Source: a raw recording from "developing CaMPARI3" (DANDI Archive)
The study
CaMPARI is a fluorescent calcium sensor that violet light converts permanently from green to red while calcium is high, marking active neurons. Its fluorescence also dims reversibly on binding calcium, the opposite sign to GCaMP. To develop CaMPARI3, the authors expressed CaMPARI1 and candidate variants in mice with viral vectors and compared them by two-photon imaging of living visual cortex.

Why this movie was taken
It is one of many such activity recordings, here of the earlier sensor CaMPARI1 (local AAV injection) in primary visual cortex of living mouse C8 (P60), at 950 nm, after photoconversion. Whether stimuli were shown is not stored; depth and scale are not given. Left: fluorescence; active neurons should darken. Right: same area, fall below each pixel's 85th percentile in this clip, in noise units (1 black, 17 white), so a calcium rise would appear white. 150 frames, about 0.27 s apart (8 raw frames averaged, 30 Hz), 0 to 39.73 s from near the start of a longer recording; central 492x492 px; smoothed in time (0.40 s) and space. The excerpt was placed to include the clearest local dip in the authors' traces, so it is not a random sample. Motion and bleaching are uncorrected; tissue movement, stray light, vessel shadows and noise mottle can also appear on the right.

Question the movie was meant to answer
Does CaMPARI1 fluorescence change over time in this field, where and when, and does any change look like neuronal activity or like an artefact?

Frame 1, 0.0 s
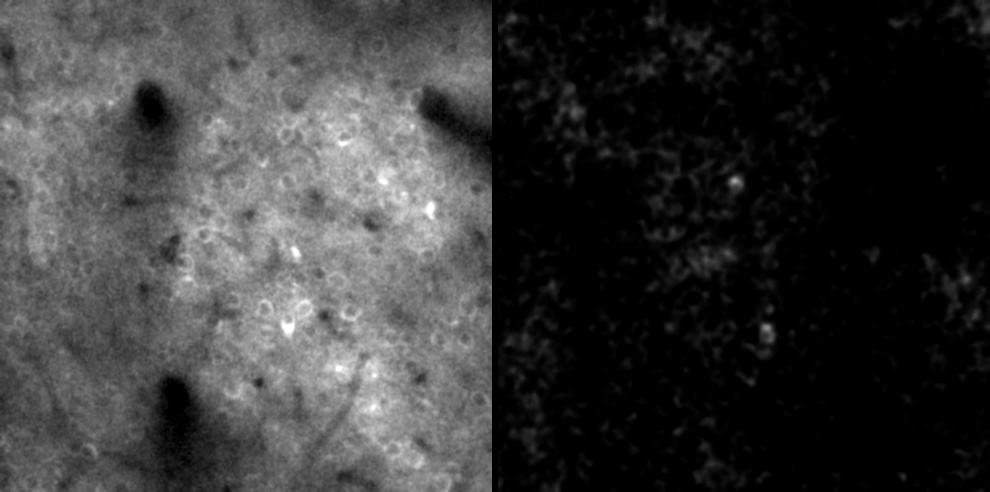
Neurons in the visual cortex of a living mouse are expressing CaMPARI1 from a virus. Many appear as rings, the cytoplasm bright around a darker nucleus, as expected for a sensor kept out of the nucleus. A few cells are filled and very bright, perhaps from heavy expression or poor health. The haze between somata is neuropil, the mesh of labelled dendrites and axons, and blood vessels, which lack sensor, leave dark gaps and shadows.

When a neuron fires, calcium enters through voltage-gated channels and binds the sensor's calmodulin, dimming its fluorescence; pumps and buffers then clear the calcium and the signal recovers. Photoconversion has already been done, so the test here is whether this reversible dimming can report ongoing activity.

At the start, most somata sit near their bright baseline, so no widespread calcium rise is evident. One compact, soma-sized dip, in the central field above the brightest filled cell, could be a neuron with raised calcium. A second lies beside that filled cell, where slight tissue movement could mimic a dip. The weak, patchy signal across the neuropil fits noise or slow drift better than firing. One frame cannot separate these; the time course of recovery should help.

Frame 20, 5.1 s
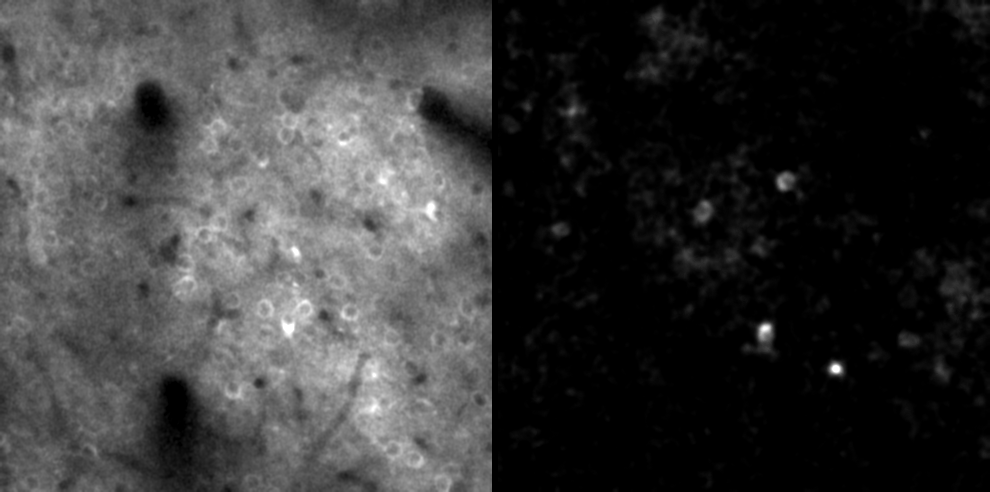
Several neurons probably took up calcium at nearly the same time. Scattered soma-sized dips were absent or barely visible until about 3.5 s, were clear by 4.3 s, and persist now. The strongest is a compact bright cell right of the brightest filled cell: its spot has faded from the fluorescence image, as expected if calcium has bound CaMPARI1. Other dips match a soma's size and shape, while most neighbours stay near baseline.

This near-synchrony suggests shared input, sensory or spontaneous, but the stimulus is unknown. Tissue movement fits poorly, because vessel edges and the brightest filled cells show no matching signals. The dip beside the brightest filled cell, which I had suspected of being movement, weakened and then strengthened with the others, so it is now more likely a neuron, though its position keeps some doubt.

The first central dip faded by about 2.7 s, consistent with calcium clearance and reversible dimming. The patchy neuropil signal changed little and still looks like noise or drift.

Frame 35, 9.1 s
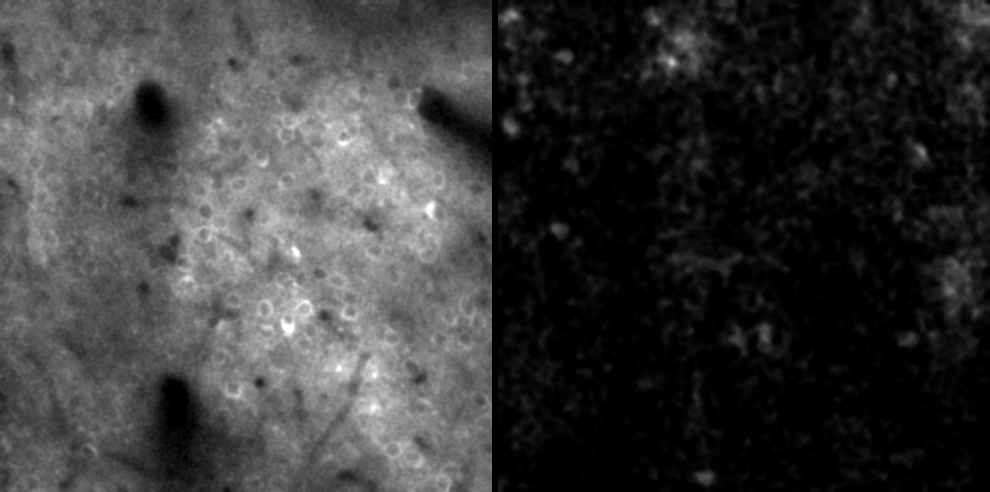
The neurons that dimmed together are returning to baseline, as expected if they stop firing, clear their calcium, and CaMPARI1 releases what it had bound. The strongest responder, the compact cell right of the brightest filled cell, stays dim to 5.9 s, is about half recovered by 6.5 s and within about 3% of its bright level by 8.5 s, and its bright spot is back in the fluorescence. That reversal at a fixed position rules out bleaching and argues against drift. The two upper-central somata recover by about 7 to 8 s, while the cell beside the brightest filled one lags and keeps a dip. This seconds-long tail probably combines calcium clearance with slow calcium unbinding, a known shortcoming of CaMPARI1 (PMC6202339).

Part of the central neuropil patch faded with the somata, so I was too quick to call it all noise; it may include local dendritic and axonal activity. The patches at the upper and right margins persist, fitting drift.

From about 8.5 s a second bout of firing probably begins. Compact dips emerge at the left margin, in the upper left, at the lower edge and below the upper-right vessel, all in cells that were not the strongest responders before. At the same time the field as a whole loses about 1.5% of its fluorescence, which could be shared neuropil activity, a change in blood vessels or a brightness change.

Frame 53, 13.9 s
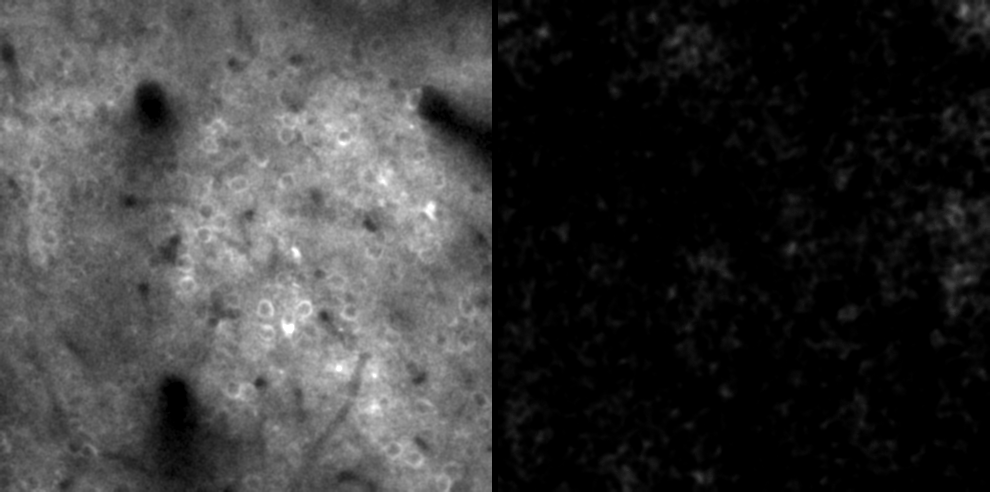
A second, more staggered bout of activity probably passes through a partly different group of neurons and then ends. Compact, soma-sized dips, mostly on the left side of the field, deepen from 9.1 s and peak near 10.1 to 11.5 s. A soma left of the upper-left vessel appears only at 11.5 s and is strongest near 12 s. Two spots beside and left of the brightest filled cell strengthen again by 10.7 s, and a lower-right soma dims too. A left-side soma and the lower-right one had already dimmed weakly near 5 s, so membership overlaps with the first bout. Nearly all fade by 13.1 s, and by 13.9 s most somata are near baseline.

The somata lose about 10 to 16% of their fluorescence at fixed positions and with different timing. Sideways tissue movement cannot explain that, because the tissue shifts by less than a pixel. Each dip rises and recovers over one to three seconds, consistent with calcium entry, clearance and sensor unbinding.

The whole field dims with the cells, by about 2% at 10.4 s, and recovers with them. That diffuse part may be neuropil activity accompanying the somatic firing or a vascular or brightness effect. The persistent right-margin patches still fit drift.

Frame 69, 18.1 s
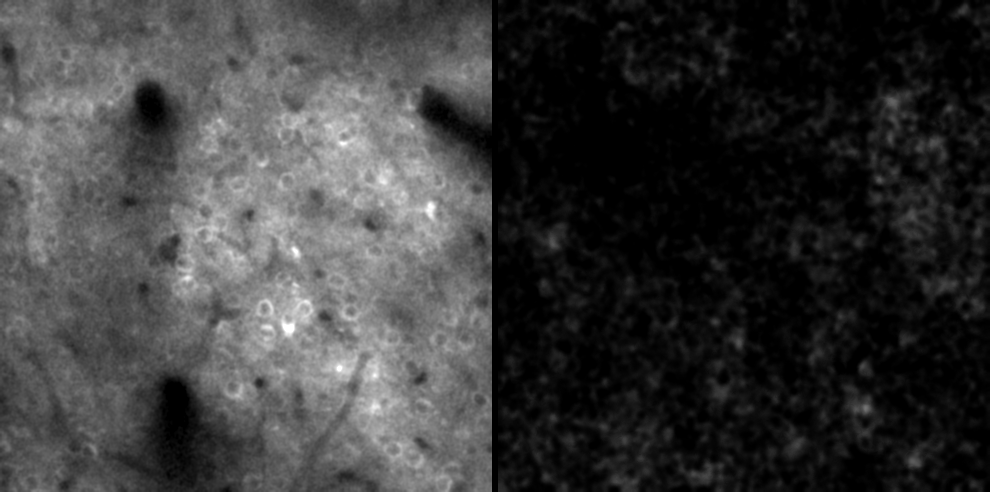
Individual neurons probably take up calcium one after another, rather than together as at 4 to 5 s. The clearest is a ring-shaped soma just right of the brightest filled cell and its ring-shaped neighbours. It is barely dim at 13.9 s, deepens by 14.7 s, is strongest at 15.2 to 16.0 s with a fall of about 11%, and is about half recovered by 17.3 s. The dip follows part of the cell's ring, as expected if calcium is dimming CaMPARI1 in the cytoplasm around the nucleus.

As that cell recovers, a cell or small cluster below it peaks at 16.8 to 17.3 s, then weakens. A cell in the upper right dims briefly near 15.2 s, and another at the lower edge fades by 16.8 s. Such staggered timing suggests different inputs or sparse spontaneous firing.

By 18.1 s, weak mottle covers much of the field. The right-margin patches I called persistent have recovered, while a separate patch in the upper right, beside the tip of the upper-right vessel, deepens to about 6% below its starting level and crosses cell borders. A shadow from that vessel or a slow local change in focus explains it better than somatic firing, though neuropil activity remains possible.

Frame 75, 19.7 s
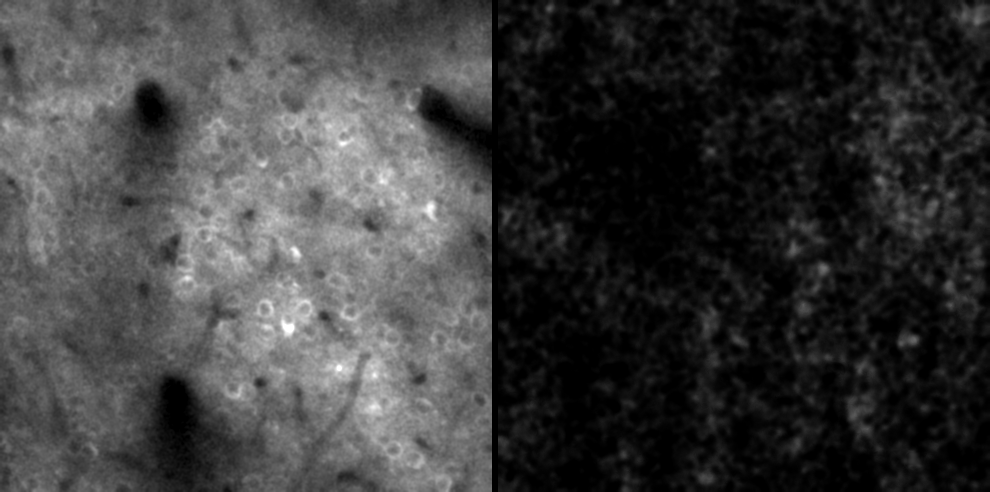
A few more neurons probably take up calcium in turn, while the tissue around them dims diffusely. A soma in the lower right emerges by 18.7 s and is still dim. A small group between the brightest filled cell and the small bright cell above it strengthens from 18.9 s, led by a spot just below and right of that small cell which loses about 11% of its fluorescence, so its onset is later. The cluster I described below the ring-shaped soma keeps fading.

The compact bright soma in the upper right, left of the filled cell near the margin, stands out from 18.4 s and less by 19.7 s. It darkens only about 3% more than its surroundings at most, and then simply follows the darkening patch around it, so firing there is uncertain.

These dips are weak, and mainly their fixed positions and different onsets set them apart from the background. The diffuse right-sided dimming now reaches the upper-right corner and crosses many cells without a clear transient. That fits a slow shadow or focus change better than somatic firing, although shared neuropil activity cannot be excluded, and it lowers confidence in the soma dips lying within it.

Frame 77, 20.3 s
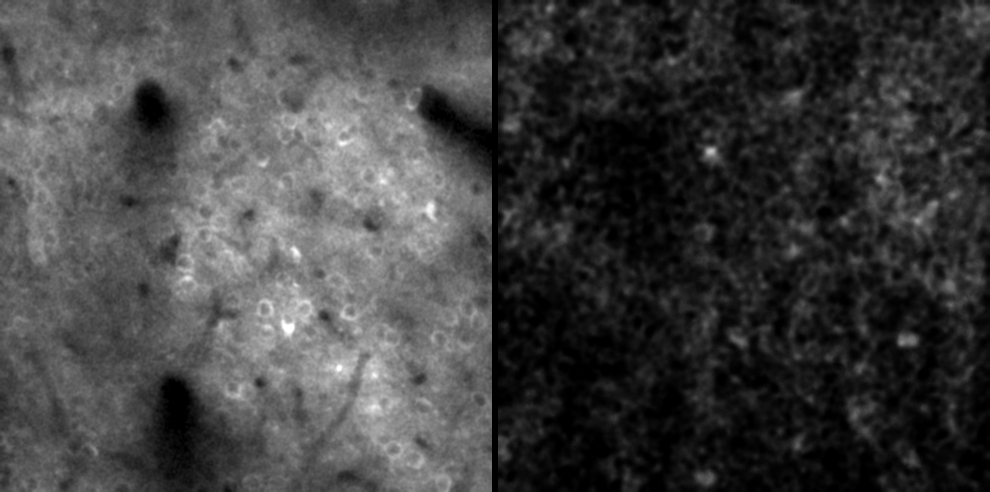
One neuron in the upper central field, right of the upper-left vessel, probably begins to take up calcium. Its soma-sized dip is barely visible at 19.7 s, clear by 20.0 s and strongest at 20.3 s, when it has lost about 14% of its fluorescence. That rise over about half a second fits calcium entering during firing and binding CaMPARI1. Its recovery is still to come, so this remains provisional. The lower-right soma stays dim, so its calcium probably remains raised or the sensor has not yet released it. Meanwhile the small group above the brightest filled cell weakens, so these cells do not share one time course.

Weak dimming now spreads quickly across the field, most strongly in its upper part, reaching about 3.6% below the bright level. It includes areas with few distinct somata, so firing of single cells does not explain it. Shared neuropil activity, a blood-vessel response and a brightness change all remain possible.

Two further dips are doubtful: one borders a dark, unlabelled gap near the top, and the other lies on the filled cell near the right margin.

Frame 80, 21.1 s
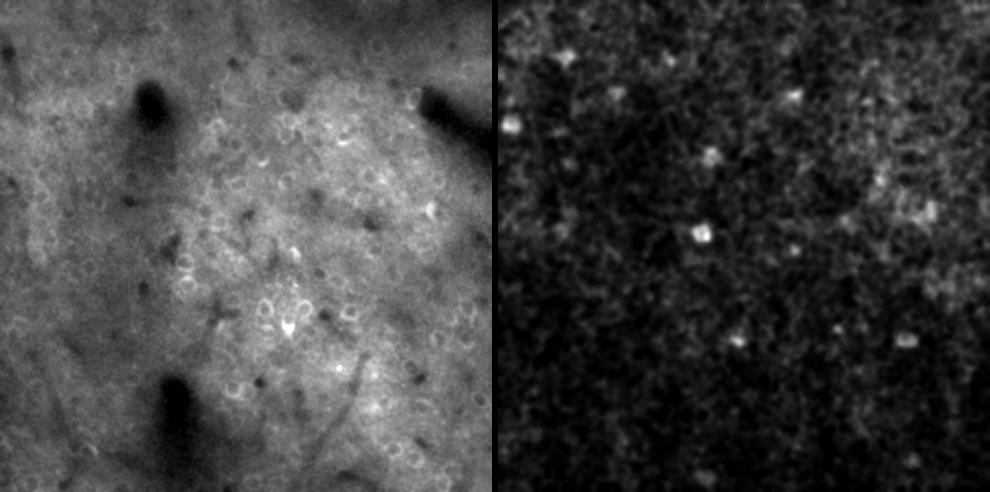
A new group of neurons probably takes up calcium almost together. The clearest is a soma left of centre, below and right of the upper-left vessel: faintly dim at 20.3 s, it is a clear ring by 20.5 s and much stronger at 20.8 to 21.1 s. That ring matches cytoplasmic CaMPARI1 around a nucleus with little sensor, so calcium binding explains it better than a moving edge. Compact dips at the left margin and in the upper left appear or strengthen by 20.8 s, and a spot left of the brightest filled cell also deepens. The left-margin and upper-left cells were also active near 10 to 11 s. Near-synchrony in separated cells suggests shared input, whose source is unknown.

The upper-central neuron from 20.3 s is already weakening, while the lower-right soma stays dim, so their calcium or sensor recovery differs.

The field as a whole is now at its dimmest so far, about 4% below its bright level, roughly 11 to 12 s after its previous low. The tissue does not shift by even a pixel, so sideways movement does not cause this; neuropil activity or a blood-vessel response to the same input are candidates, and a brightness change is not excluded. The filled cell near the right margin darkens within this background, and fine banding around it makes calcium entry there uncertain.

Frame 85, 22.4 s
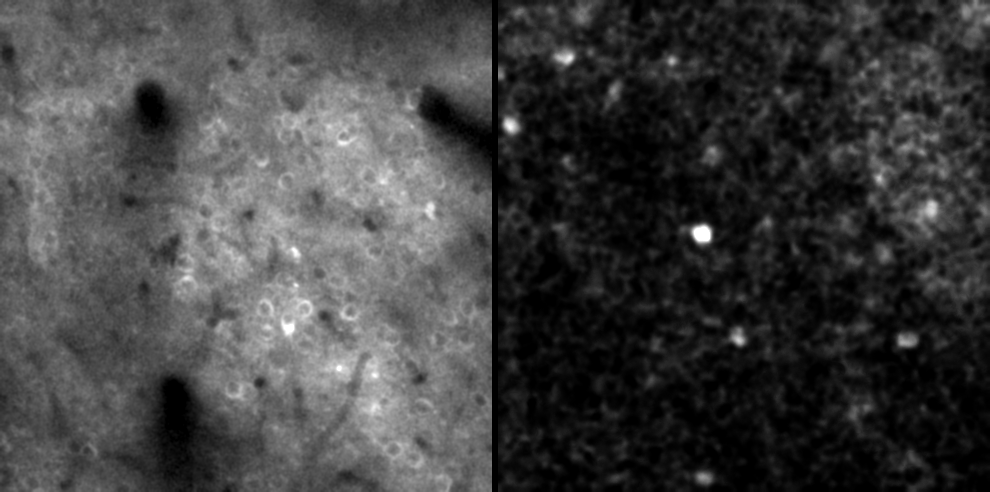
The neuron left of centre probably keeps firing, so calcium builds up and holds more of its CaMPARI1 in the dim state. Its dip grows from a ring at 21.1 s to what looks like a filled disc by 21.6 s, but only because the display reaches its white limit. In the fluorescence itself the loss keeps growing to about 20% by 22.4 s and remains a ring, deepest in the cytoplasm and shallower over the nucleus. That fits a sensor kept out of the nucleus and gives no sign of a nuclear calcium signal.

Its apparent partners at the left margin, in the upper left and left of the brightest filled cell stay dim, and a soma at the lower edge strengthens, supporting sustained activity or slow sensor recovery. The lower-right soma also remains dim, while the upper-central neuron keeps recovering.

The doubtful dip beside the unlabelled gap fades by about 22 s after lasting little more than a second; it is larger than a small sideways shift would produce, so a brief calcium rise there is possible. The field-wide dimming holds almost steady, at 3.5 to 4%, so whatever causes it is sustained rather than a flicker.

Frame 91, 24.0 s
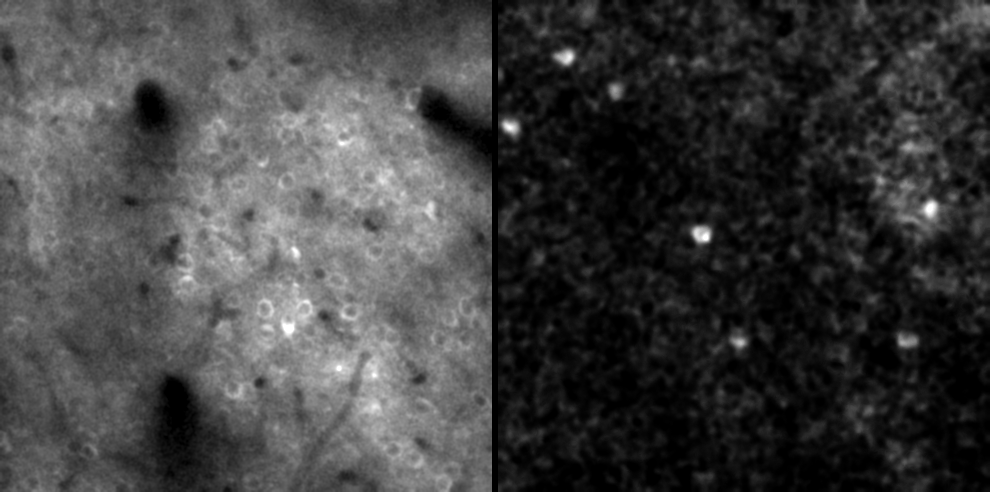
The neuron left of centre is probably starting to clear its calcium, letting CaMPARI1 brighten again. Its fluorescence is lowest, about 20% down, near 22.9 s; it begins to rise by 23.5 s and is 15% down at 24.0 s, roughly three seconds after the dip first became strong. The lower-edge soma recovers sooner, as does the upper-central neuron, whereas the upper-left, left-margin and lower-right cells and the spot left of the brightest filled cell remain dim. The near-synchronous onset therefore gives way to cell-by-cell recovery, probably reflecting differences in firing and calcium load. A soma left of the upper-left vessel strengthens by 22.9 s and then weakens, fitting a later, brief calcium rise.

The filled cell near the right margin dims further, peaking around 23.2 to 23.7 s, about 15% down and 8% more than its surroundings. Calcium entry is now the likelier reading: it dims with the other active cells, and even a one-pixel sideways shift, more than the tissue makes, would cost it only about 4%. Its setting in the darkened, banded upper-right patch and a possible shift in depth keep some doubt.

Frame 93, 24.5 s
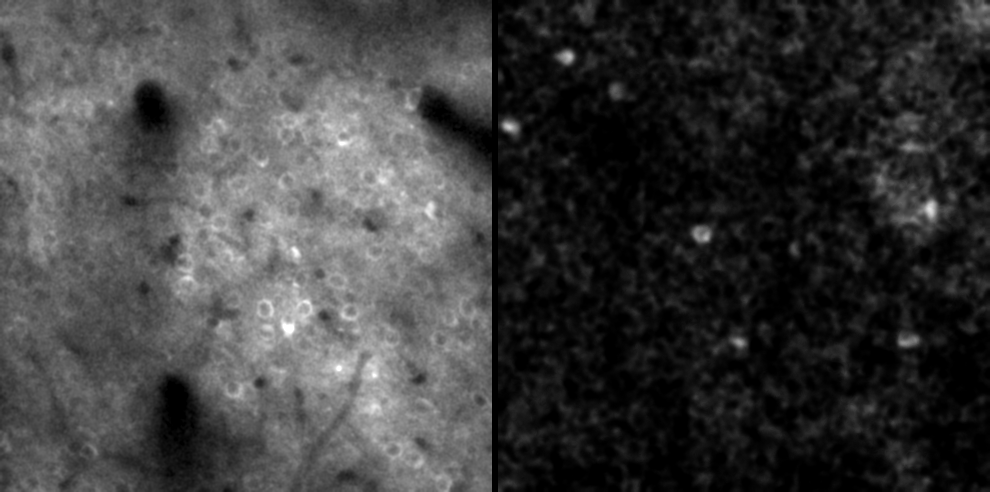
The neuron left of centre continues to clear its calcium, so more of its CaMPARI1 returns to the bright, calcium-free state. Its dip falls steadily through 24.3 s and by 24.5 s its fluorescence is only about 10% down, half the peak loss, with the ring of cytoplasm and weaker centre plain again.

The upper-left and left-margin cells and the soma left of the upper-left vessel also weaken, so recovery is now shared by most of this group. The lower-right soma and the spot left of the brightest filled cell change little, so their calcium may still be raised or their sensor slow to unbind. The diffuse dimming across the field starts to lift at the same time, as expected if it and the somata respond to one shared event, whether the diffuse part is neural or vascular.

The filled cell near the right margin begins to brighten with these cells. That fits calcium clearance better than tissue settling, since no comparable displacement accompanies it. A faint dip at the small bright cell above the brightest filled cell is too weak to call firing.

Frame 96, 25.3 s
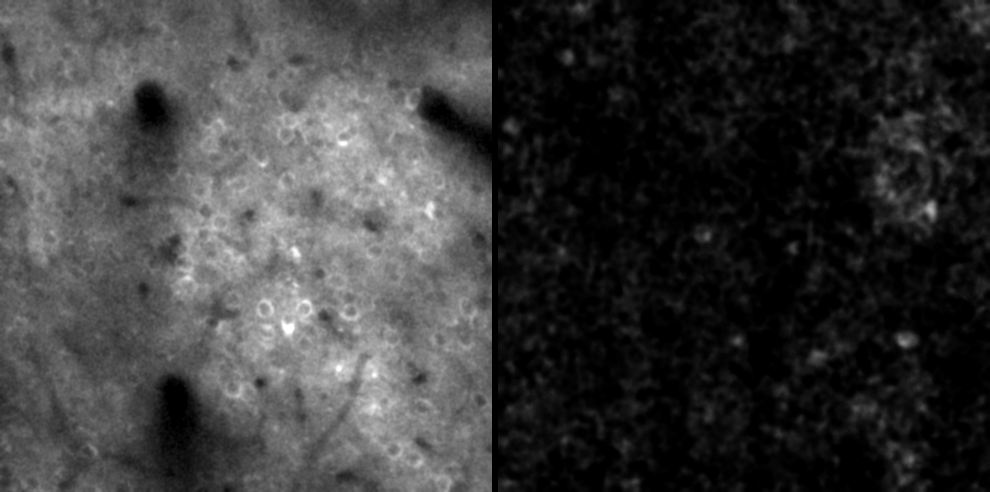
The neurons that became active together near 21 s have now cleared much of their calcium, returning most of their CaMPARI1 to its bright state. The neuron left of centre keeps only a faint ring: its loss falls from about 19% at 23.5 s to 6% by 25.3 s, so about two thirds recovers in under two seconds. The upper-left and left-margin cells, and the soma left of the upper-left vessel, fade alongside it. The spot left of the brightest filled cell, which had lagged, now follows.

The lower-right soma weakens least and has been dim for over six seconds. Repeated firing or slow calcium clearance could explain this better than a local shift, since that region stays in place. A compact cell to its left starts to dim as the others recover, so it follows a different schedule.

Weak mesh fades across much of the field, so the diffuse dimming recovers with the somata. The round, banded patch in the upper right persists across several cells while its filled cell only partly recovers. Its lasting darkness beside the tip of the upper-right vessel fits a shadow or local focus change better than movement; neuropil activity is not excluded.

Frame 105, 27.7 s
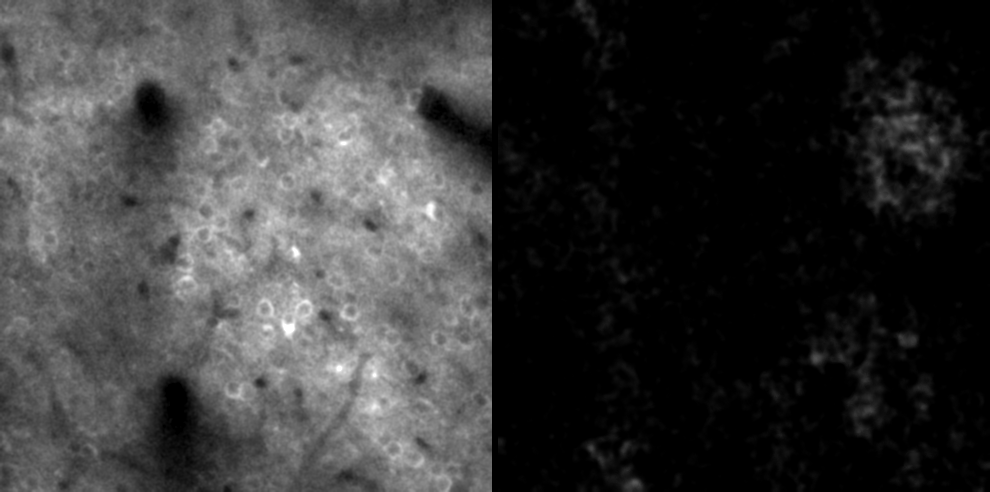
Most neurons that fired around 21 s are now at or near baseline. The cell left of centre loses its last faint ring by about 26.1 s, and the left-margin cell and the spot left of the brightest filled cell also fade, as expected once calcium is cleared and CaMPARI1 returns to its bright state. The filled cell near the right margin recovers over the same period, by about 27.2 s.

Two lower-right cells do not follow. The soma that has been dim since about 18.5 s recovers only by half, from about 12% to 7% below its bright level, and then holds there. The compact cell to its left stays 7 to 9% down, although its outline becomes hard to tell from weak local mottle. Both probably keep some calcium bound, through continued firing or slow clearance.

Diffuse dimming vanishes across most of the field by 27.7 s, including where no cell was active. This shared brightening probably adds to the recovery of the somata.

The round patch in the upper right persists without banding, about 7% below its starting level. Its spread across many cells, with no soma outlines, argues against somatic firing; a shadow from the adjacent vessel or a local focus change is likelier, but neuropil activity remains possible.

